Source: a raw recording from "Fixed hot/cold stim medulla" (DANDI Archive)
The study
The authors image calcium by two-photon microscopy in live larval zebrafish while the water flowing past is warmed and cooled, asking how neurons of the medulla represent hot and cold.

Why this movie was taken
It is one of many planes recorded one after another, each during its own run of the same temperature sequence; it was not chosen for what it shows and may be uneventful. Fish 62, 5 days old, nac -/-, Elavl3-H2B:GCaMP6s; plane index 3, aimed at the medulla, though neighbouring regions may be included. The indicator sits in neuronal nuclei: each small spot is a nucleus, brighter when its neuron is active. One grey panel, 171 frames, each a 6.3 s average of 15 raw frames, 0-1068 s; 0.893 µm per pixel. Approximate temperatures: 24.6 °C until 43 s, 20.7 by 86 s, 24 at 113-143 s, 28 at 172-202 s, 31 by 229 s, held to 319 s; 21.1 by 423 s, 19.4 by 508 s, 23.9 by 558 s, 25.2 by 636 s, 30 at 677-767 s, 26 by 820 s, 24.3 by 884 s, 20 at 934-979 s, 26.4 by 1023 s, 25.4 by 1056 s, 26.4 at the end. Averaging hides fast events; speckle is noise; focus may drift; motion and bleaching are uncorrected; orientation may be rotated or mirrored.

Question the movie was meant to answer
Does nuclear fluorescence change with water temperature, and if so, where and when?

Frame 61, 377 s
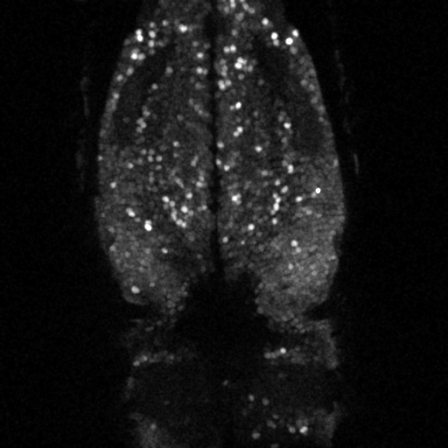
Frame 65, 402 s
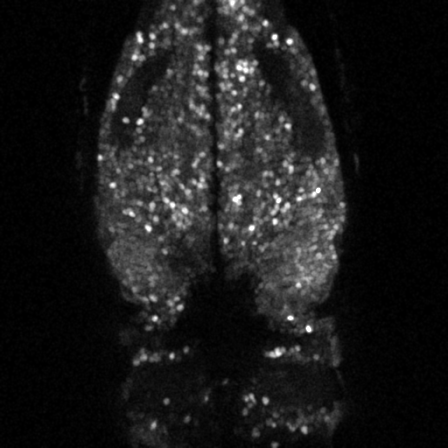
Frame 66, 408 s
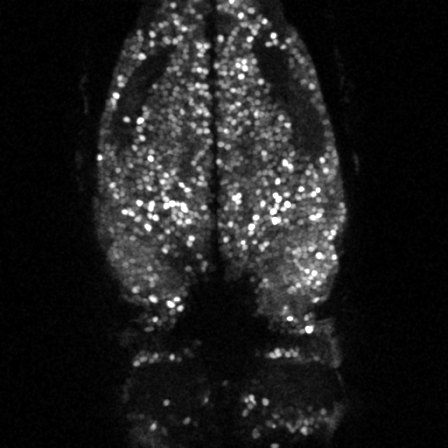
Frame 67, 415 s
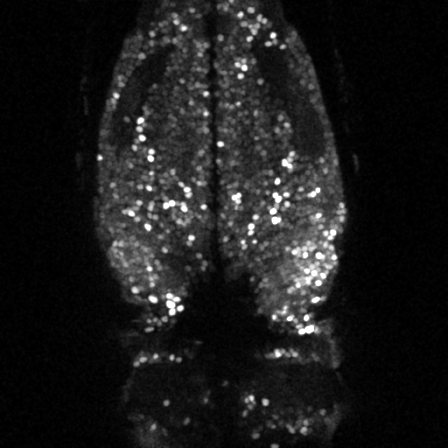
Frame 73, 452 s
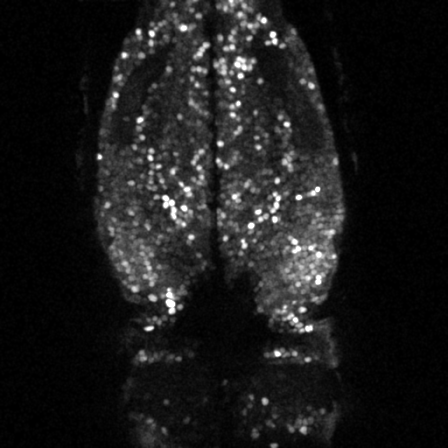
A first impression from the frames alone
A single near-global calcium volley during smooth cooling, over within about one averaged frame. Seen: at 402 s many dim nuclei rise in softened tissue. At 408 s hundreds are bright on both sides, with outline, neuropil and already bright cells in place, and by 415 s most have dimmed. Seen: no event of this breadth appears in the first or third cold period, although the water reached similar temperatures. Known: H2B:GCaMP6s decays over seconds, so such a steep collective fall implies a brief, common drive. Inference: a brainstem-wide motor, arousal or escape state triggered around a steep fall from heat, rather than a graded cold code. A seizure-like or neuromodulatory event is also possible. Caveat: the section moved slightly between 396 and 402 s.

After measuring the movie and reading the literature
Half the imaged hindbrain cells brighten together
While the water was cooling, about half of the measured nerve cells in one slice of a baby zebrafish's hindbrain brightened together within about 13 seconds, the largest of several bursts during the cold, and a slightly blurred picture just before it suggests, without proving, that the fish moved.

Two limits come first. There is no tail record, and the averaged frames cannot order movement and activity. The burst was largest in one plane of one fish, recorded once.

The rise itself is there. At 408 s, as the water cooled through about 22.5 °C, 317 of 606 measured nuclei brightened and 4% dimmed. Both sides took part. In close-up, dim nuclei brighten where they already lay. A depth shift should produce gains and losses, and a gain change should lift the darkest tissue more than it did. Still, frame 65 is blurred and the fine texture of quiet tissue stays altered for several frames, so a small depth step may add to the rise.

The reader's description was too narrow. The rise spans two frames; 149 of 317 joiners still held more than half of it at 415 s; and activity remained high to about 502 s. It was not single. The mean of all medullary nuclei, with no selection, peaks again at 427, 452, 477 and 496 s. These later peaks are smaller and include more dimming nuclei. Rises of 30–34% also occur in the first and third cold periods. Caudal nuclei mostly peak later, and eight on the left stay very bright until about 528 s.

Four of five other movies show a 29–33% rise at the same ramp phase, none reaches 52%, and none shows the five-burst train. Activity goes with cold in five of six movies, but rises occur over a range of temperatures, so a threshold is not shown.

Was it movement? In this movie four of eight broad rises follow a blurred frame; in fish 73 one of four does, strikingly, at steady temperature. In the other four movies it is 0 of 25. Pooled tests on 14 blurred frames are positive, weaker without fish 73, and continuous correlations are mostly absent. A motor or arousal burst on a cold response is my best reading for this recording, at about even odds, and does not extend to cold rises in general.

Averaging matters. Each frame sums 15 raw frames, so cells firing seconds apart would look synchronous, and the display clips the brightest. Averaging would not create a two-frame rise in half the nuclei. The projection is not an issue: this is one plane.

The nearest paper read, PMC8996001, reports a slow hindbrain calcium surge in anaesthetic cooling; PMC6134141 maps swim-related hindbrain activity. What is left as new is a single broad, recurring burst in mild cooling. Raw frames, tail tracking and a repeat in this plane would settle it.

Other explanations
1. Cold recruitment without a motor event (about 0.25). For: same ramp phase in 4 of 5 movies, usually with no blurred frame before it, and a plateau to about 502 s. Against: in this movie just over half of joiners drop within one frame while water still cools.
2. Arousal or neuromodulatory burst without movement (included in the 0.5 above). Cannot be separated.
3. Seizure-like event, spreading depolarisation or cooling calcium surge (about 0.1). For: caudal ROIs peak later and 8 left ROIs stay very bright until about 528 s. Against: 168 of 317 joiners lose at least half their rise in one frame, activity resumes at 427 s, and early/peak ratio in the field shows only a weak trend with position (rho = -0.12, p = 0.03).
4. Depth shift or gain change as the main cause (about 0.1). Against: 52% up, 4% down, nuclei in place. For: blur at 402 s and a lasting drop in texture match.
Remaining about 0.05: other.

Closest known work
Nearest opened: PMC8996001 (passages read; figures not seen). Same: two-photon calcium imaging of larval zebrafish hindbrain, widespread calcium rise during cooling; its Figure 4 caption describes it. Differs: anaesthetic cooling (11 °C in the example), a slow surge likened to spreading depolarisation, not a brief rise around 22 °C.
PMC6134141 (passages read). Same: hindbrain population activity in restrained swimming larvae with tail recording. Differs: visual stimulus, no temperature, struggles excluded.
PMC12393609 (passages read): brain-wide activity with tail movements after dopamine depletion.
PMC4841782 (abstract only): whole-brain activity and spontaneous locomotion.
PMC10572325 (abstract only): cold-evoked bursting in fly sensory neurons; an analogy.
Left as new: one recording of a broad brief rise in mild cooling, followed by smaller ones.

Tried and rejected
Depth or gain: up/down balance and in-place brightening against; baseline-nucleus test weak; texture test unfavourable. Uniqueness: same rise fraction in all frames and five other movies; "single" rejected, "largest here" kept. Train in other planes: not found. Fixed temperature threshold: not supported. Travelling wave: weak trend only. Movement from blur: positive in this movie and fish 73, negative in four. Decay constants and onset order: not measurable at 6.3 s.

